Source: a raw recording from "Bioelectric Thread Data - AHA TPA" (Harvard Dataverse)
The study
The authors make fibrin threads seeded with human iPSC-derived cardiomyocytes (WTC-GCaMP6f line) and 5% cardiac fibroblasts, meant to carry excitation between pieces of heart tissue. Optical mapping was collected to measure their electrical and calcium behaviour. This is one of repeated, non-independent trials on one thread, unpaced or paced at various rates.

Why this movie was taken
One thread (RPMI/B27 culture, inferred from file names) is paced at 1.5 Hz, site logged as "top right": 12 pulses, first at 0.29 s, then every 0.667 s. Four panels show one field. Top: voltage-dye camera (di-4-ANEPPS), raw left, -dF/F (0-2%) right; dominated by motion and vibration, not a reliable voltage readout. Bottom: GCaMP6f, raw left, dF/F (0-15%) right, brighter = higher calcium. Channel identities are inferred. 409 frames of 20 ms (averaged from 1 ms), 0-8.18 s, the whole recording. Field logged as 12 mm, apparently 60 µm per displayed pixel. Change is relative to a running baseline, lightly smoothed; motion is uncorrected, and glow beside tissue may be scattered light. Use of a contraction blocker is not recorded.

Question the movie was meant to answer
Does calcium in the thread change during pacing, where and when, and how does any change relate to the stimuli?

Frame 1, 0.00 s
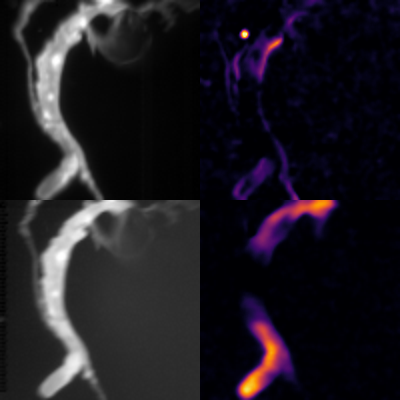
The thread is a fibrin gel cord packed with human iPSC-derived cardiomyocytes and a few fibroblasts. It curves through the 12 mm field and ends in a blunt stub at its lower end, with thin strands alongside. In cardiomyocytes generally, an action potential opens L-type calcium channels, the entering calcium triggers further release from the sarcoplasmic reticulum, and the rise drives contraction. SERCA and the sodium-calcium exchanger then clear it. Gap junctions pass depolarization between cells, so a well-coupled thread should carry a stimulus along its length as a calcium wave. GCaMP6f reports this with a lag, trailing the electrical event. Pacing at 1.5 Hz tests whether each pulse captures the tissue and how far excitation spreads.

The first pulse is still 0.29 s away, yet GCaMP6f is already raised in two separate stretches, the upper arch and the lower bend with its stub, while the middle stays near baseline. This calcium cannot come from the logged train; it probably reflects spontaneous beating or an earlier stimulus. One frame cannot show whether the two regions are rising or falling, or whether they are linked. The silent middle could be poorly coupled, sparsely populated, or simply not yet excited. Edge-hugging signal in the voltage-camera panel suggests motion, not a membrane-potential map.

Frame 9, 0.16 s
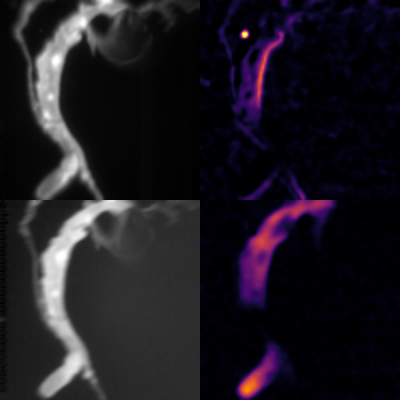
The thread is conducting a calcium wave downward from its upper arch before any logged pulse. The GCaMP6f front advances about 2.5-3 mm into the formerly quiet middle in 0.16 s, roughly 1.5-2 cm/s. That is slow: other human stem-cell cardiomyocyte cultures conduct at about 13-16 cm/s (PMC10813327), so gap-junction coupling or sodium current may be sparse here, or recovery incomplete. Behind the front, calcium is already falling at the top end of the arch, which therefore fired first.

In the lower bend, calcium clears from the upper part first and the stub stays highest, so its trailing edge retreats downward at a similar speed. The simplest reading is two successive waves travelling the same way, the lower one being the tail of an earlier beat. The middle was therefore at least partly recovered tissue awaiting excitation, not a block, though the front has not yet crossed the remaining gap. Two waves so close together probably come from stimuli given before the record began: in two unpaced recordings this thread beat only once in about 8 s, starting in its middle or lower part. Edge signal in the voltage-camera panel lengthens along the same stretch, consistent with contraction moving the thread.

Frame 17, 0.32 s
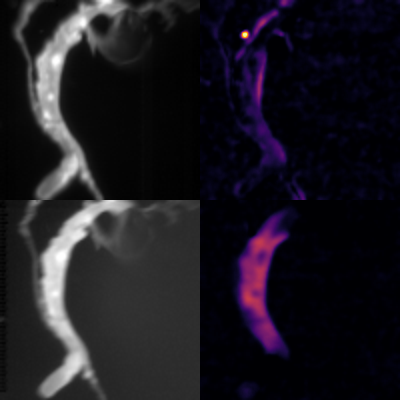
The thread carries the same calcium wave on through the middle and into the start of the lower bend. The front covers about 3 mm in 0.16 s, again near 2 cm/s, and its concave side runs slightly ahead. Calcium clears behind it at the top end and in the stub, now almost at baseline. The front is entering bend tissue whose earlier transient decayed only about 0.1 s ago, so these cells recovered and fired again, supporting successive waves and ruling out block here.

The 0.29 s pulse did not launch this wave. With only about 30 ms elapsed, no new rise shows at the top end, which is too early to judge capture; cells there may still be refractory.

Two spots bright in the raw image look weak in dF/F, but their absolute GCaMP6f rise is close to that of the tissue around them. Their resting fluorescence is simply higher, from thicker or autofluorescent material, so they are not evidence of inactive cells. A diffuse voltage-camera signal runs slightly ahead of calcium in the lower thread, so it may include some depolarization, though motion could also explain it.

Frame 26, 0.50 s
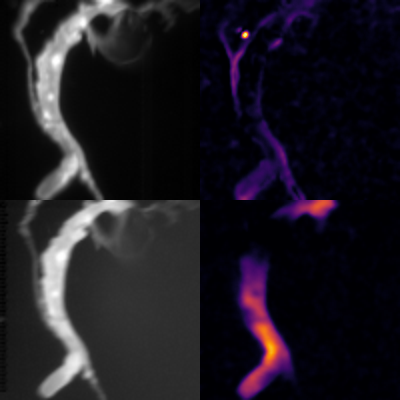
The thread finishes conducting its wave: calcium travels round the bend and fills the stub by about 0.48 s. The front again moves near 2 cm/s, and the trailing edge follows at a similar pace, so cells recover in the order they fired. The bend looks strongest in this wave because its resting GCaMP6f is dimmer; its absolute rise is only modestly larger than that of the middle, so dF/F does not show that its cells release more calcium.

Meanwhile, tissue beyond the arch, at the upper right, begins a new calcium rise at about 0.36-0.38 s, then brightens and spreads toward the thread. This is roughly 70-90 ms after the pulse and near the logged electrode site, compatible with capture plus local delay and GCaMP6f lag. One response cannot prove capture, but a chance spontaneous beat is unlikely in a thread that beat once in about 8 s when unpaced.

In the stub, diffuse voltage-camera signal again precedes calcium, by about 0.1 s, which favours some depolarization because movement caused by contraction should follow calcium. The thin side strand shows voltage-camera signal without calcium. It flickers as much in unpaced recordings while the thread is silent, so vibration is a better explanation than tugging by the thread.

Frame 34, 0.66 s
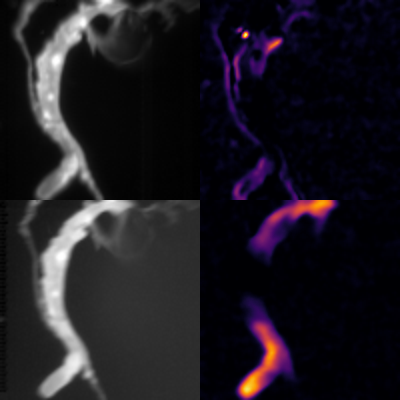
The thread launches its next calcium wave while the last one is still ending. Calcium from the upper-right tissue enters the arch and runs down it, its front covering about 2.5-3 mm in 0.16 s, again near 2 cm/s. The older wave's trailing edge retreats through the middle at a similar pace, so about 2-2.5 mm of low-calcium tissue stays between them. The new front thus follows into tissue that has cleared calcium, and shows no block so far.

The previous front passed this part of the arch about 0.67 s earlier, which is the pacing interval. That supports earlier pacing as the origin of the wave already under way when the record opened.

The stub keeps brightening after the front arrived. Its calcium takes about a quarter of a second to peak, as it does elsewhere along the thread, so the slow rise is a general property of these cells, probably immature release plus indicator lag. The stub's diffuse voltage-camera signal meanwhile shrinks toward a rim. Repolarization of the interior, with edge movement left over, could explain this as well as contraction could.

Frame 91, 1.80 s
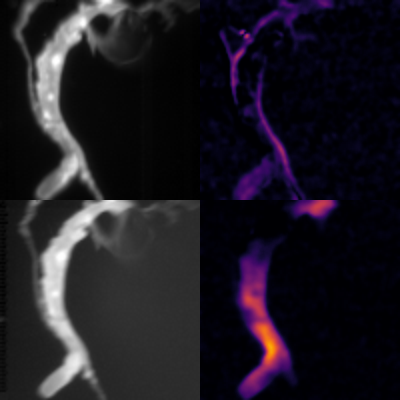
The thread has settled into one wave per pulse. Calcium reappears in the upper-right tissue by about 1.72 s, within 100 ms of the third pulse (1.62 s), matching the delay after the first. The wave traced at 0.66 s crossed the middle into the stub by about 1.14 s, and its successor did the same by 1.80 s. GCaMP6f looks nearly identical at those two moments, one pacing interval apart, so recovery keeps up without visible beat-to-beat alternation.

The pulse-to-stub delay, roughly 0.8 s, exceeds the 0.67 s interval, explaining why a new wave starts before the last finishes. The two islands that stay dim in dF/F are seen on each pass; they rise together with their surroundings over a brighter resting level, so conduction runs through the area normally.

This strongly supports 1:1 capture, and the pre-train wave fits the same rhythm, so pacing probably began before the record. A matching intrinsic rhythm is unlikely: unpaced, this thread beat only once in about 8 s, and paced at 1.7 Hz it followed the shorter interval.

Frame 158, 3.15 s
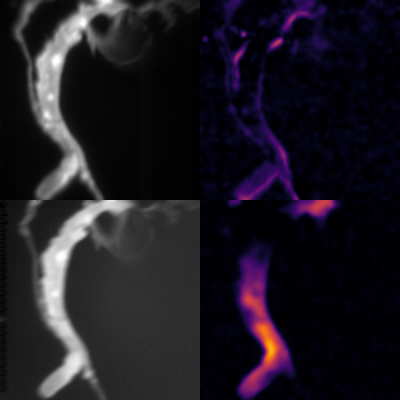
The thread holds a steady one-wave-per-pulse rhythm through two more stimuli. At this same phase, about 0.2 s after pulses three, four and five, GCaMP6f has nearly the same distribution and strength, so I see no alternation, dropped wave or progressive slowing.

Between pulses four and five, one wave leaves the upper-right tissue and descends at about 2 cm/s; the next begins there by about 3.05 s, roughly 90 ms after pulse five. Both that tissue and the stub keep calcium raised for roughly 0.5 s, leaving less than 0.2 s near baseline. Clearance, probably by SERCA and the exchanger, therefore keeps up, but with little spare time. At this speed, successive waves are about 1.3 cm apart, close to the thread's visible path length, so two overlap during much of each cycle.

The thin side strand now fires on its own. Calcium in a knot on it rises at about 2.6 s, some 0.3 s after pulse four, and decays over half a second; the strand's upper end follows from about 2.95 s, too close to pulse five to be its response. The knot stays in place, so these are real transients, probably from a few cardiomyocytes poorly coupled to the thread.

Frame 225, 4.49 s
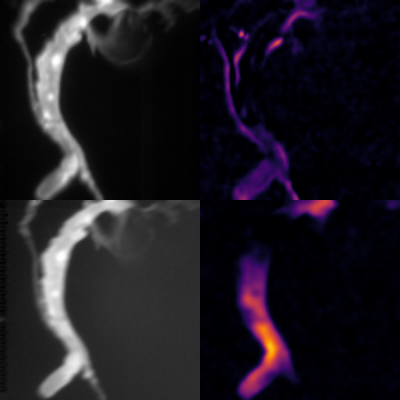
The thread conducts two more waves, from pulses six and seven, without visible change. GCaMP6f at about 0.2 s after pulses five, six and seven has nearly the same reach and strength, so I see no alternation or rundown of release. The pulse-six wave descends at about 2 cm/s and enters the stub only about 0.1 s after calcium there returns near baseline. Cells at the far end thus recover narrowly but repeatedly, as do cells elsewhere along the thread. Calcium in the upper-right tissue is rising again by about 4.39 s, roughly 100 ms after pulse seven.

A small patch farther toward the logged electrode side fires once. Its calcium begins to rise at about 4.23 s, some 60 ms before pulse seven, peaks near 4.4 s and then decays, so the pulse did not trigger it. Together with the upper side strand, whose own transient peaked near 3.2 s and faded by about 3.7 s, it looks like a small group of cells beating independently of the thread.

The side strand's voltage-camera signal differs between beats although the calcium pattern repeats, which favours vibration over membrane potential.

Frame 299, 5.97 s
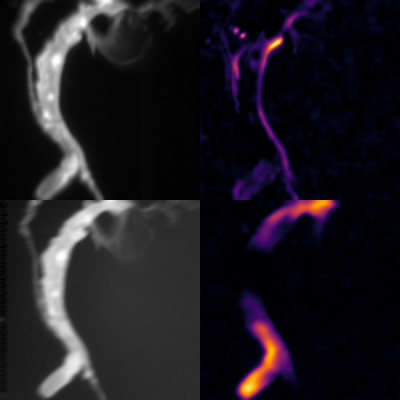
The thread carries the waves from pulses eight and nine with no visible rundown. The current frame catches the cycle later, about 0.35 s after its pulse rather than 0.20 s, so the changed wave positions are timing, not a conduction change. At matched phase, about 0.35 s after pulses eight and nine, GCaMP6f has nearly the same reach and strength. The front still averages about 2 cm/s, and the stub is near baseline for only about 0.1 s before it refills. Calcium reappears in the upper-right tissue by 5.73 s, about 107 ms after pulse nine, again consistent with 1:1 capture.

The small patch toward the electrode stays quiet after pulses eight and nine while the thread answers both. It is therefore not a relay from electrode to thread.

The voltage camera's edge signal along the main thread matches at this phase and shifts between the thread's sides during the cycle. The thread lacks this rhythm in unpaced recordings, so contraction sway locked to the beat probably causes much of it. Inside the thread, a fainter signal sweeps the same way about 0.1 s ahead of calcium, which fits depolarization.

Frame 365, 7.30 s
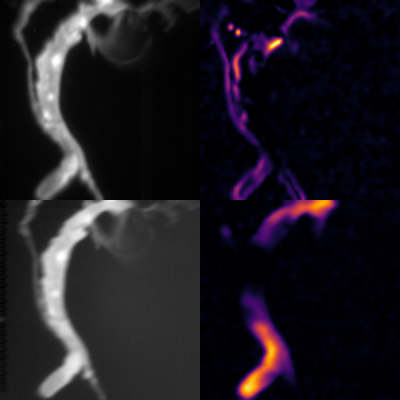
The thread conducts the waves from pulses ten and eleven with no sign of fatigue. About 0.35 s after pulses nine, ten and eleven, GCaMP6f has nearly the same reach and strength, so release and clearance still balance at 1.5 Hz. The pulse-ten wave descends at about 2 cm/s and refills the stub by 7.14 s, roughly 0.1 s after it cleared. Calcium reappears faintly in the upper-right tissue at 7.06 s, about 100 ms after pulse eleven, again fitting 1:1 capture.

The side-strand knot fires a second transient, rising from about 7.2 s, some 4.6 s after its first, with seven beats of the thread passing in between. In two other paced recordings it also repeats about every 5 s. These cells therefore seem to keep their own slow rhythm, and neither the pulses nor the thread's waves capture them.

The voltage-camera edge pattern along the main thread repeats after pulses nine, ten and eleven, as expected of movement locked to the beat, whereas the side strand's pattern changes. Vibration of that slack strand fits better than membrane potential.

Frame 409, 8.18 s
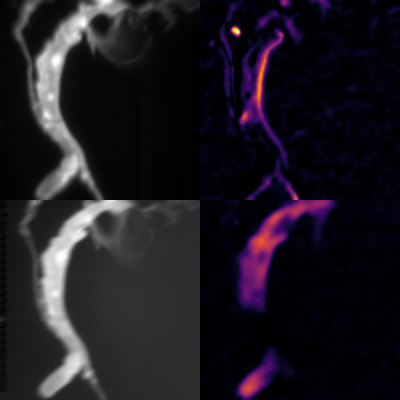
The thread answers the last logged pulse (7.62 s) as it answered the earlier ones. Calcium in the upper-right tissue is absent 60 ms after it and present by about 110 ms, while pulse eleven's wave refills the stub by 7.86 s. The new wave then descends the arch to the middle. GCaMP6f has nearly the same reach and strength 0.56 s after pulses eleven and twelve, so I see no late block or rundown.

On the side strand, calcium fades in the knot and appears just above it from about 7.7 s, so activity creeps slowly along that strand while the thread beats at its own pace.

A diffuse voltage-camera signal moves from the lower middle through the bend into the stub between 7.60 and 7.76 s, roughly 80-100 ms ahead of calcium. That order fits depolarization triggering release, so this channel is not all motion, although its bright edges still suggest movement.

The record ends with the last wave in transit, before the next beat would be due. One-to-one pacing is strongly supported. This recording cannot show the rhythm stopping, but unpaced recordings of the same thread show only one beat in about 8 s.

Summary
The thread is a chain of coupled cardiomyocytes that relays each beat as a travelling calcium wave. Excitation presumably passes between cells through gap junctions and triggers the calcium release that GCaMP6f reports; SERCA and the sodium-calcium exchanger probably clear it. A wave was already descending the arch at 0.00 s, before the first logged pulse, with the tail of a still earlier one in the bend and stub. From the first pulse on, calcium rose in the upper-right tissue about 85-115 ms after every pulse, then moved through arch, middle and bend to the stub at roughly 2 cm/s. It reached the stub about 0.8 s after the pulse, longer than the 0.67 s interval, so a new wave started before the last had finished (0.50, 5.97, 8.18 s). The bend saw twelve complete, evenly spaced waves, the pre-train one and those of pulses 1-11, with no dropped beat or alternation. The twelfth pulse's wave was still in transit at the end. A diffuse voltage-camera signal led calcium by about 0.1 s, so that channel carries some depolarization beneath its motion.

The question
Yes. Calcium rises and falls along the whole main thread, once per pulse, starting near the logged electrode side and ending in the stub. The frames at 0.50, 1.80, 5.97 and 8.18 s show this order, and the spacing is a steady 0.67 s. The fixed delay and direction strongly support 1:1 capture. Other recordings of the thread agree: unpaced, it beat once in about 8 s in each of two trials, starting in its middle or lower part, and at 1.7 Hz it followed the shorter interval. The wave before the first logged pulse is therefore best explained by pacing that began before the record, although this movie does not show that pacing.

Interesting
1. Conduction is slow, near 2 cm/s; other human stem-cell cardiomyocyte tissues reach about 13-16 cm/s (PMC10813327) or 25 cm/s (PMC5705709). It fell to about 1.7 cm/s at 1.7 Hz and was near 2.8 cm/s in the isolated unpaced beats. Incomplete recovery therefore probably costs some speed, but the rested thread is still slow, which points to coupling or sodium current. The unpaced waves started elsewhere, so that comparison is tentative. Connexin-43 staining, and speed at several rates from one site, would test it.

2. Every part of the thread, not just the stub, has only about 0.14 s near baseline between waves. The stub need not fail first: in the 1.75 Hz trial the upper-right tissue followed each pulse, but every third wave died in the arch after a lengthening delay, until 1:1 conduction returned at about 5.5 s. The arch, also among the slowest stretches here at about 1.6 cm/s, is the likely weak point. A rate ramp with cell-density and connexin staining there would test this.

3. Small clusters off the main thread fire on their own. A side-strand knot fired at about 2.6 and 7.2 s, the strand's upper end at about 2.95 s, and a patch toward the electrode at 4.23 s, just before a pulse. They ignore pacing, so the pulses do not excite everything in the field and the main thread probably fires by conduction. Separate staining of these strands for cardiomyocytes and gap junctions would show why. Confidence is good that they are calcium transients, lower on their source.

The bend's slight growth in dF/F is mostly a falling baseline: its absolute rise stays flat, so it is not evidence of calcium loading. The dim islands rise about as much as their neighbours over a brighter resting signal, so they need not be inactive cells.

